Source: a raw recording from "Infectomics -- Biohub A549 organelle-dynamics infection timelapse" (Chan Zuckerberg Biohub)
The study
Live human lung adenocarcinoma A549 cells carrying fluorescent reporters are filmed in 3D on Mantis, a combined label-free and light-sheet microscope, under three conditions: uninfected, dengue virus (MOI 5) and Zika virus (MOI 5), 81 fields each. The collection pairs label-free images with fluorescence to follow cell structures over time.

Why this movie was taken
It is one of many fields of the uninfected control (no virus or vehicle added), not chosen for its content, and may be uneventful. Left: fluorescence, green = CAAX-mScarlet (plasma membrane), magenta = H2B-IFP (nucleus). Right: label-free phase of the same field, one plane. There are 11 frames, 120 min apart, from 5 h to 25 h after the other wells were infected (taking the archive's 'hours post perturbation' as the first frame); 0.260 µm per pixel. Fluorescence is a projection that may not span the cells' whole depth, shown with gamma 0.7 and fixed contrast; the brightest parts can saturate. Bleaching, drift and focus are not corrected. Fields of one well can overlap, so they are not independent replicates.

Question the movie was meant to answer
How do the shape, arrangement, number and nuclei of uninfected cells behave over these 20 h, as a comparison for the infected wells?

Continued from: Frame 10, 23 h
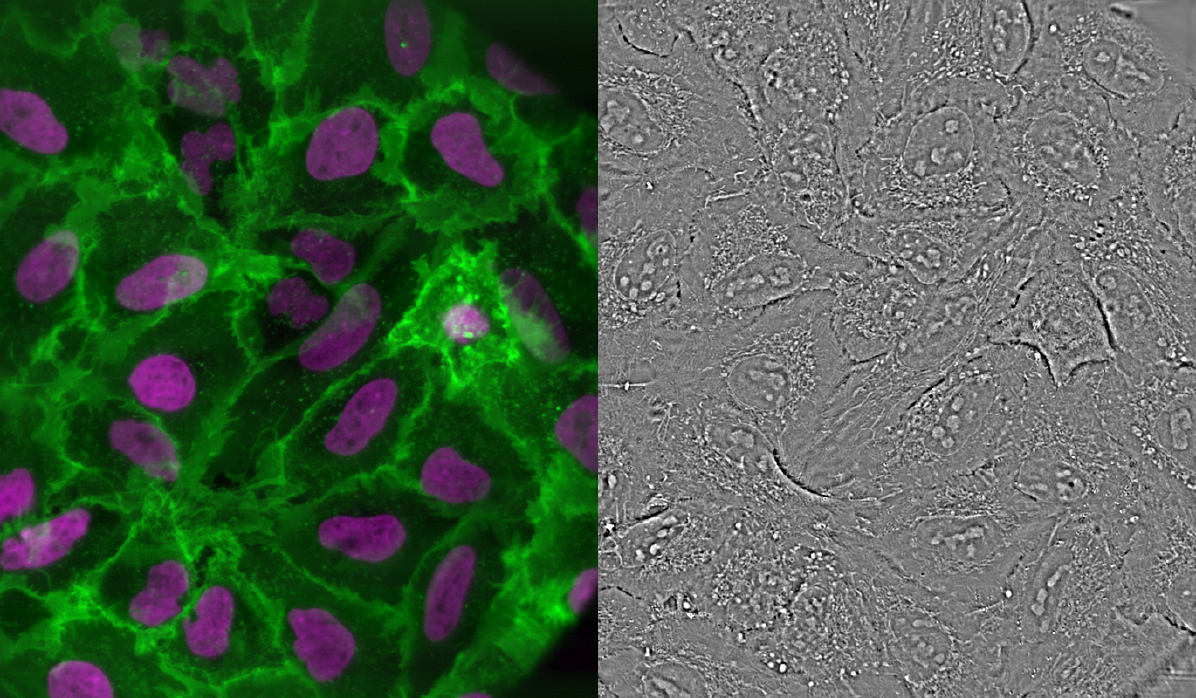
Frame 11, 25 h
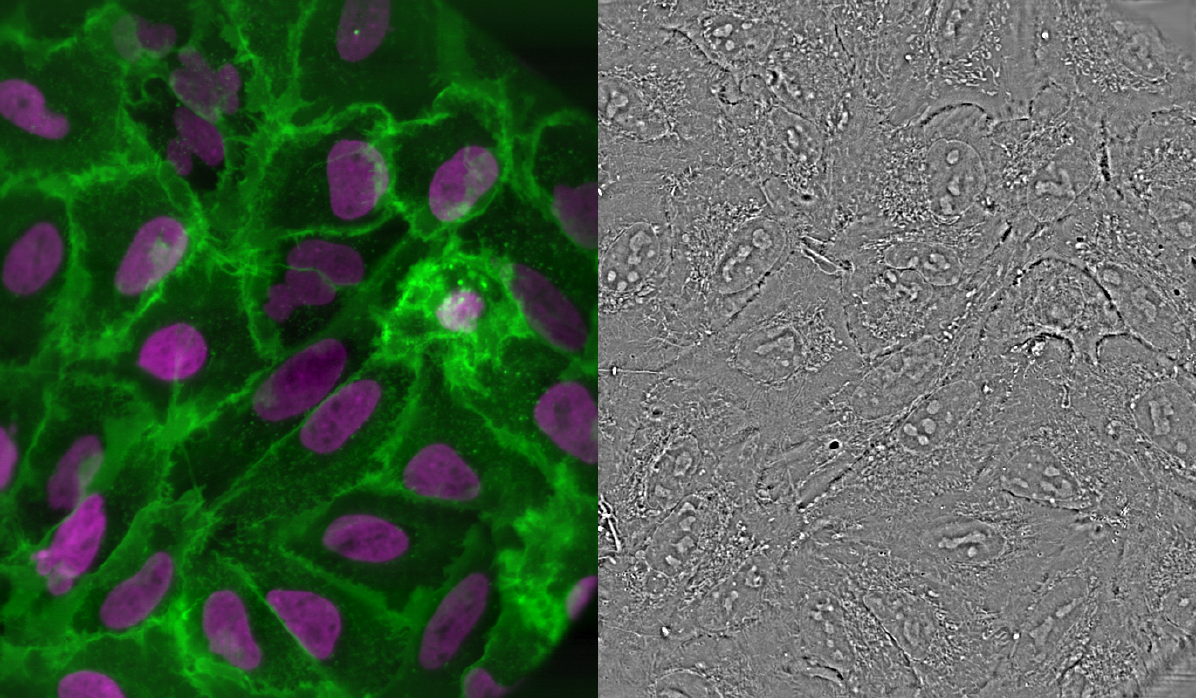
The burst of divisions has ended: no nucleus is condensed and no new pair is clear, so the recent daughters are respreading and recovering interphase form. The lower-left daughters' nuclei have lost their bean shapes and moved from about 15 to 25 µm apart. The central pair is recovering unevenly: one nucleus is smooth, its sister still lobed, and the CAAX border between them supports completed cytokinesis. The dim upper-left nuclei also remain irregular.

Migration is remodelling contacts. One central nucleus has moved about 17 µm to lie parallel with its neighbour, and the tangled membrane nearby has resolved into long, straight borders, probably as elongated cells align under tension.

The bright left-border nucleus, a probable daughter from 23 h, keeps its buds, now a cluster at one end, so they were not lost in recovery; they may be nuclear blebs or micronuclei from missegregation. A separate H2B body about 2 to 3 µm wide lies just off the dim nucleus next to the compact cell. A similar body has been beside that nucleus since 11 h, so it is probably a lasting micronucleus.

The compact right-hand cell remains attached around its small nucleus. CAAX signal over the nucleus is more than double its 19 h level; ruffling, contraction or internal membrane accumulation could explain this. Overall, this uninfected sheet has divided and spread with no clear death.

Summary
A549 cells crawl by actin-driven protrusion, remodel their contacts and divide, so together they fill open substrate, which shrank from about 30% of the field at 5 h to about 1% by 23 h. At 5 h CAAX-mScarlet outlined an incomplete sheet with a large free edge and internal gaps. From 7 to 9 h cells spread over the gaps while a cell from beyond the edge advanced toward the sheet. By 11 h two small daughters probably replaced it, and they respread by 13 h. A second cell was caught in mitosis at 13 h, rounded with condensed H2B chromatin and retraction fibres, and had become two flat daughters by 15 h. Migration closed much of the remaining edge by 17 to 19 h, when a third division appeared as two compact nuclei. A cell rounded at 21 h and was flat again by 23 h, probably after dividing. Central and lower-left nuclei were replaced by pairs at 23 h. By 25 h the sheet covered nearly the whole field, with interphase nuclei and some cells elongated side by side.

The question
The movie answers it partly. Shape and arrangement are clear: cells flatten, exchange neighbours and close the sheet (5, 11, 15 and 25 h). Nuclei in view rise from roughly 20 to 30, but cells also cross the borders, so this is not a growth rate. About five divisions are well supported (11, 13 to 15, 19 and two at 23 h), with about four more probable (one at 9, one at 21 and two at 23 h), yet only one mitosis was clearly caught directly. Interphase nuclei are mostly oval, often misshapen after division and sometimes without one. No death is clear. Misshapen nuclei, buds and temporary rounding therefore occur without infection, but one field cannot set their frequency or show a viral difference.

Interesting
First, several nuclei are lobed or notched after division and recover unevenly: the 19 h pair smoothed by 21 h, a daughter of the first division stayed bean- or dumbbell-shaped until about 19 h, and one from the second is still lobed at 25 h. A left-border nucleus was also deeply cleft at 19 h and smooth at 21 h with no division between. Uneven envelope reassembly, missegregation or pressure on the nucleus could each contribute. I am fairly confident of the pattern, not the cause. Imaging every few minutes with lamin and centromere markers would separate these.

Second, a compact cell at the right stays attached without visible division from 5 to 25 h, its nucleus about half the usual area, while CAAX signal over it more than doubles after 19 h. Membrane also overlay it at 9 to 11 h and then cleared, so such a rise can reverse. It could be contracted, stressed, accumulating internal membrane or partly covered by a neighbour. The change is clear, the cause unknown; full 3D stacks with endosome, actin and caspase reporters would test it.

Third, a probable daughter of the 23 h left-border division bears small buds at 23 h and a larger cluster at 25 h, and a small H2B body, probably a micronucleus, stays beside another nucleus from 11 to 25 h. I am confident both are real, less sure of their origin. Lamin and cGAS staining could show ruptured envelopes, but rupture is not sufficient for cGAS recruitment (PMC9894866) and in one reporter system micronuclei did not activate STING (PMC10837050), so innate signalling would have to be measured directly.

